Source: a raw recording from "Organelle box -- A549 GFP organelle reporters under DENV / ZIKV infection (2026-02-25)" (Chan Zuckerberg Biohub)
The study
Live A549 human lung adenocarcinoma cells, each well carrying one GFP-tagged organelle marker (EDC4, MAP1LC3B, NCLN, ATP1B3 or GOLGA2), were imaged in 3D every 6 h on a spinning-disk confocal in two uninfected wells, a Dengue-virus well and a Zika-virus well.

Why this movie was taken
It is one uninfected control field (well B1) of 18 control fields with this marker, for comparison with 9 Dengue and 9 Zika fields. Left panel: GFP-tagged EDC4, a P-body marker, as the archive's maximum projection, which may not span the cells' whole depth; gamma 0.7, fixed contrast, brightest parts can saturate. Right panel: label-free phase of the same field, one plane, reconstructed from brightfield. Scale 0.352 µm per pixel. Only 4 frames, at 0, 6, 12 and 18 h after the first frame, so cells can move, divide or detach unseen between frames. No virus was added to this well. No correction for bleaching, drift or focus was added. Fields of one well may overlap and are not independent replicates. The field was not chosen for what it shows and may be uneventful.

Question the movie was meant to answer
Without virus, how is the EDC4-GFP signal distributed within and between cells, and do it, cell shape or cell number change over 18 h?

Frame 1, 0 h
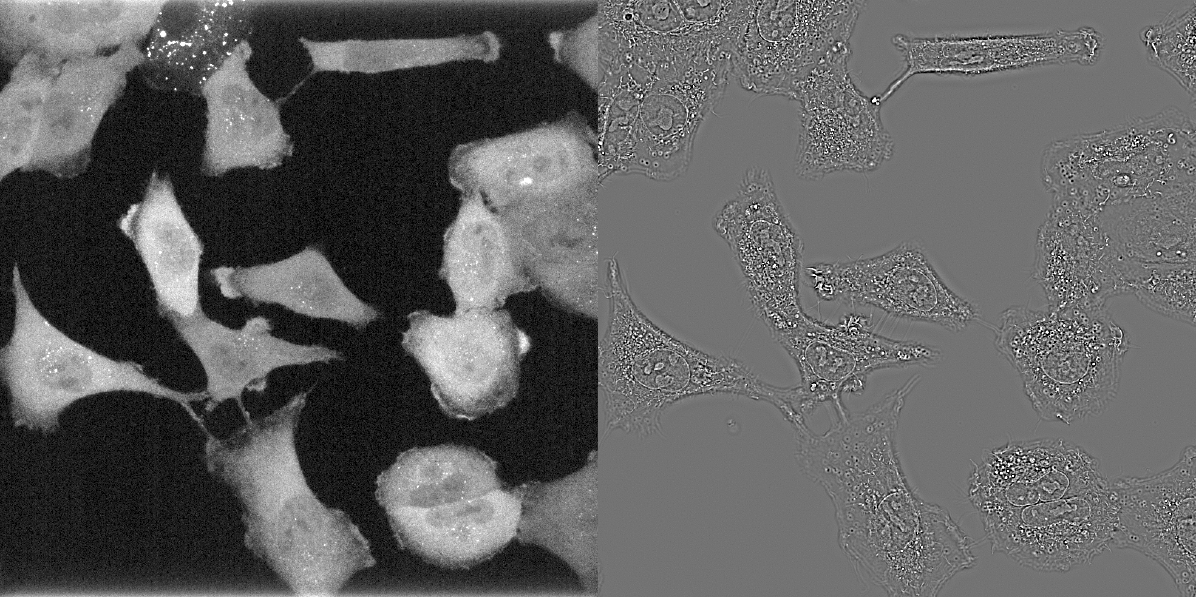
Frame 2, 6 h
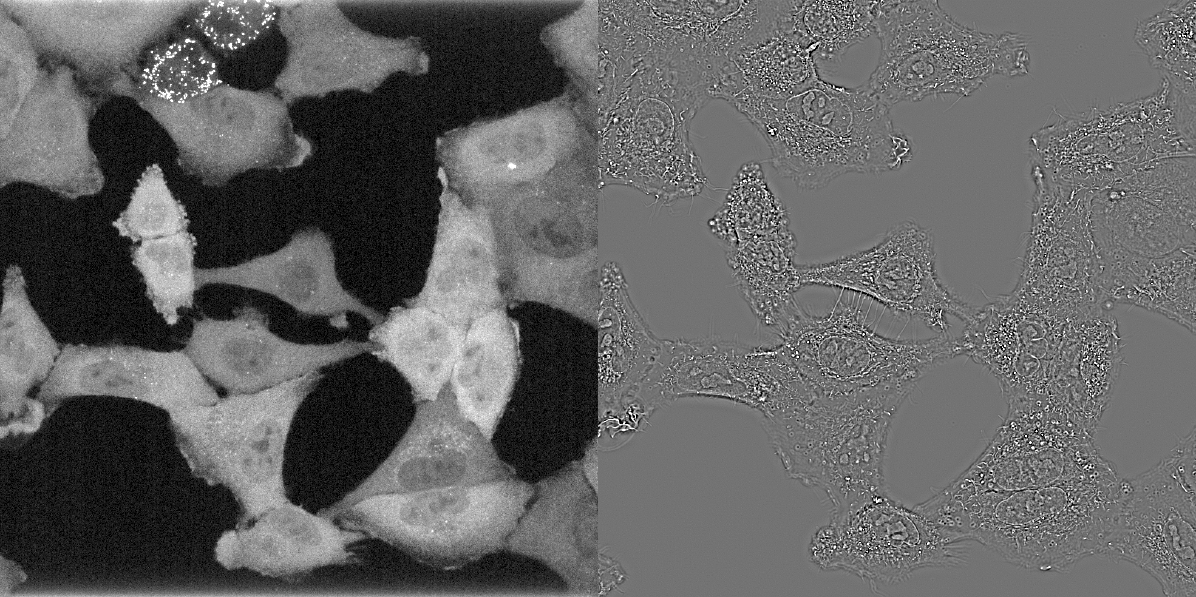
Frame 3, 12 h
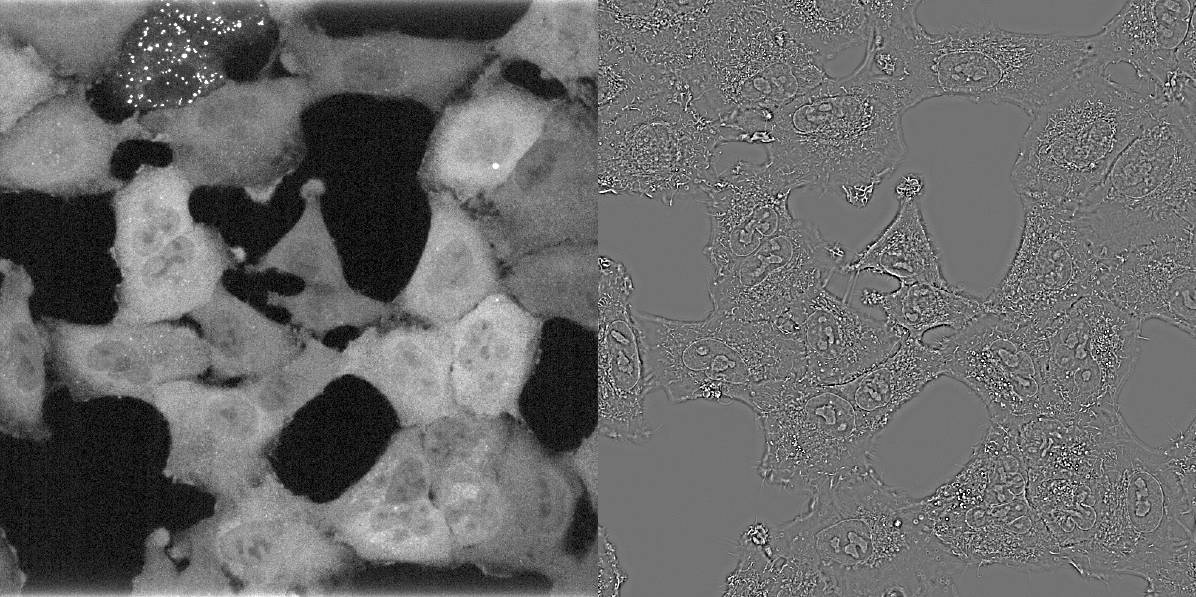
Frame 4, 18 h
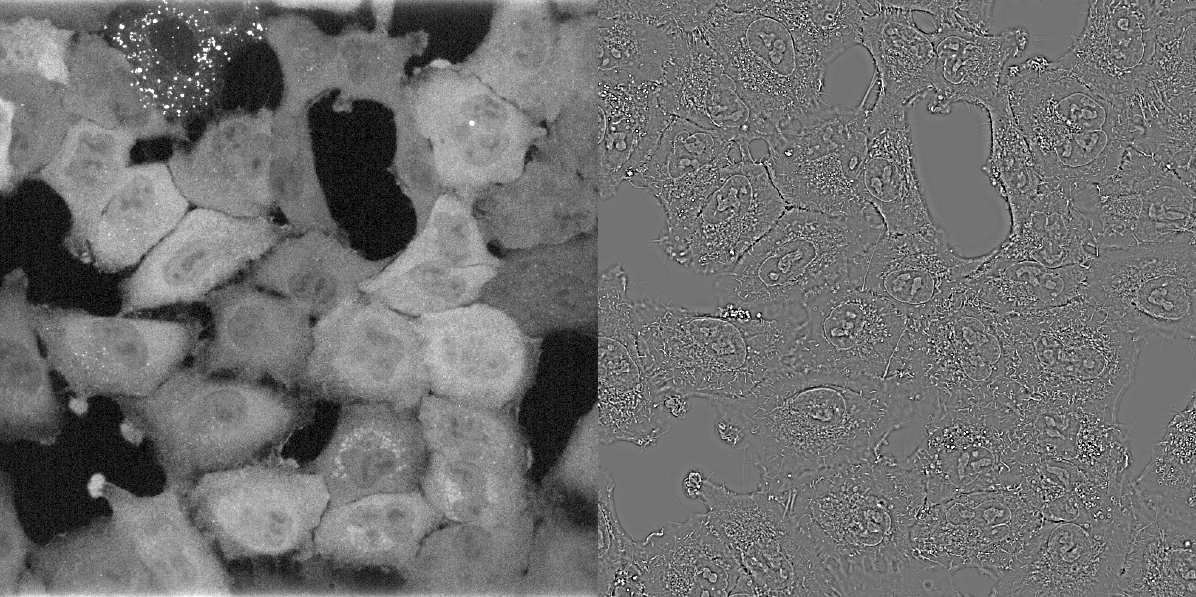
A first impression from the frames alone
A perinuclear ring of soft EDC4-GFP spots develops in one cell, with patches in adjoining cells. A fine cluster of spots lies beside the nucleus of the dimmer lower-pair cell at 6 h. Soft patches occupy adjoining cells at 12 h, and at 18 h one cell shows a ring of spots around its nucleus. These spots are softer and more nucleus-hugging than the scattered upper-edge puncta, so this looks like a different state and not a weaker version of the same one. EDC4-GFP in P-bodies gathered near the nucleus, tagged protein in autophagic or lysosomal compartments, and autofluorescent lysosomes are all possible. The clustering in neighbours suggests shared ancestry or a local cue. Identity between frames is likely but unproven.

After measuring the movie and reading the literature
Faint spots beside the nucleus, identity untested
In one dim uninfected lung cancer cell, faint green spots form an arc beside the nucleus; the spots are real, but whether they are new, and whether they are P-bodies, other organelles or natural cell glow, cannot be told from this movie.

What the claim needs and lacks comes first. Identity needs untagged cells, co-markers and the z-stack; development needs the same cell followed. None is available, so cause and identity are untested.

The spots are real in one cell. At 18 h a dim cell carries an arc of faint spots beside its nucleus. A strict detector finds 10 positive and no negative peaks there, and 0-1 positive in four smooth regions of the same frame. The arc fills 7 of 12 sectors and lies no closer to the nucleus than the cytoplasm in general. At the loosest threshold positive and negative peaks are nearly equal (21 and 16).

Development is not shown. The upper cell of the lower pair already has 11 spots beside its nucleus at 0 h, and 9 at 6 h, each with 3 negative peaks. Yet the 0 h spots read sharper (2.26 px) than those at 6 h (3.04) or in the 18 h arc (2.92), so a shift from sharp to soft remains possible. The link from the 6 h cell to the 18 h cell is unproven.

Softness is unsettled. The arc is dimmer than the upper-edge puncta. Stacks give equal widths, while single-spot fits make the arc wider (2.5 against 1.8-2.2 px), and saturation can widen bright spots. It reads wider than sharp puncta of two other control fields, but dim injected spots also read too wide. Neighbour patches are too weak to count as spots.

Clear repeats are 2 of 5 movies, one cell each, both infected; of three uninfected movies none is clear and one is weak. The main field shows that virus is not required, but frequency with and without virus was not measured.

Could processing make it? Maximum projection can lay spots from above or below a nucleus into an apparent arc, merge overlapping cells and skew noise upward; smooth regions share that skew but not the peaks. Resizing and gamma affect width and faintness. Six-hour gaps can make separate cells look like one history.

I favour ordinary perinuclear granular material, P-bodies with weak organelle signal or autofluorescence, at 0.55. All 3 clear cells are dim, but dim cells without an arc were not counted, and a brighter cell has patches. Phase correlation found nothing but could not have been decisive. The nearest paper opened, PMC9987799, treats EDC4 in P-bodies and shows no such arc in the passages read. A limited search found no match, which is weak evidence of novelty.

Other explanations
1. All are P-bodies, small or slightly out of focus (about 0.25). For: EDC4 is the tagged protein; juxtanuclear sharp clusters are common by eye in two control fields; in the Zika region the stack goes from amplitude 0.51 and width 2.05 px at 0 h to 0.22 and 2.90 px at 18 h, though the cell was followed by eye only. Against: sharp and soft spots side by side in 2 cells argue against a uniform focus error, not against depth differences.
2. A distinct EDC4 state that develops (about 0.12). For: width 2.26 px at 0 h, 3.04 at 6 h, 2.92 at 18 h. Against: clustered at 0 h already, width estimates are noisy, identity of the 18 h cell with the 6 h cell is unproven.
3. Local cue or shared ancestry (about 0.05): neighbour patches are weak and cells are unlinked; not testable.
4. Noise, display or overlapping cells (about 0.03): smooth regions give 0-1 peaks. Overlap needs the stack.

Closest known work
Nearest opened: PMC9987799 (passages). Same: EDC4 in cytoplasmic P-bodies of human cells. Differs: HEp-2 cells transfected with nuclear-targeted EDC4, stained with antibodies; no perinuclear arc in the passages read. Left as new: only the faint arc in live A549, whose identity is unknown.
PMC4284759 (passages): EDC4 coincides with raptor in P-bodies, T lymphoblasts; no arc in the passages read.
PMC9445497 (passages): autofluorescence, lysosomal compartments included, confounds GFP imaging; mainly C. elegans.
PMC3630112 (passages): Dcp1a in 3T3-L1 and HeLa; no arc in the passages read.
PMC8973892 and PMC10624656 (not opened, abstracts): autofluorescent granules in microglia.

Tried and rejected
Phase-granule correlation: no excess in the arc cell, no positive control. Field-wide spot density: falls in most fields but mixes noise, edges and confluence, so not used. Local-contrast map: dominated by nuclei and edges. Loosest detector: nearly as many negative as positive peaks in the arc, replaced by the stricter one. Similar spot brightness across cells as a sign of autofluorescence: rejected, the detection floor forces it. My first draft said the arc is not broader than the upper-edge puncta; single-spot fits disagree with the stacks, so this is withdrawn.

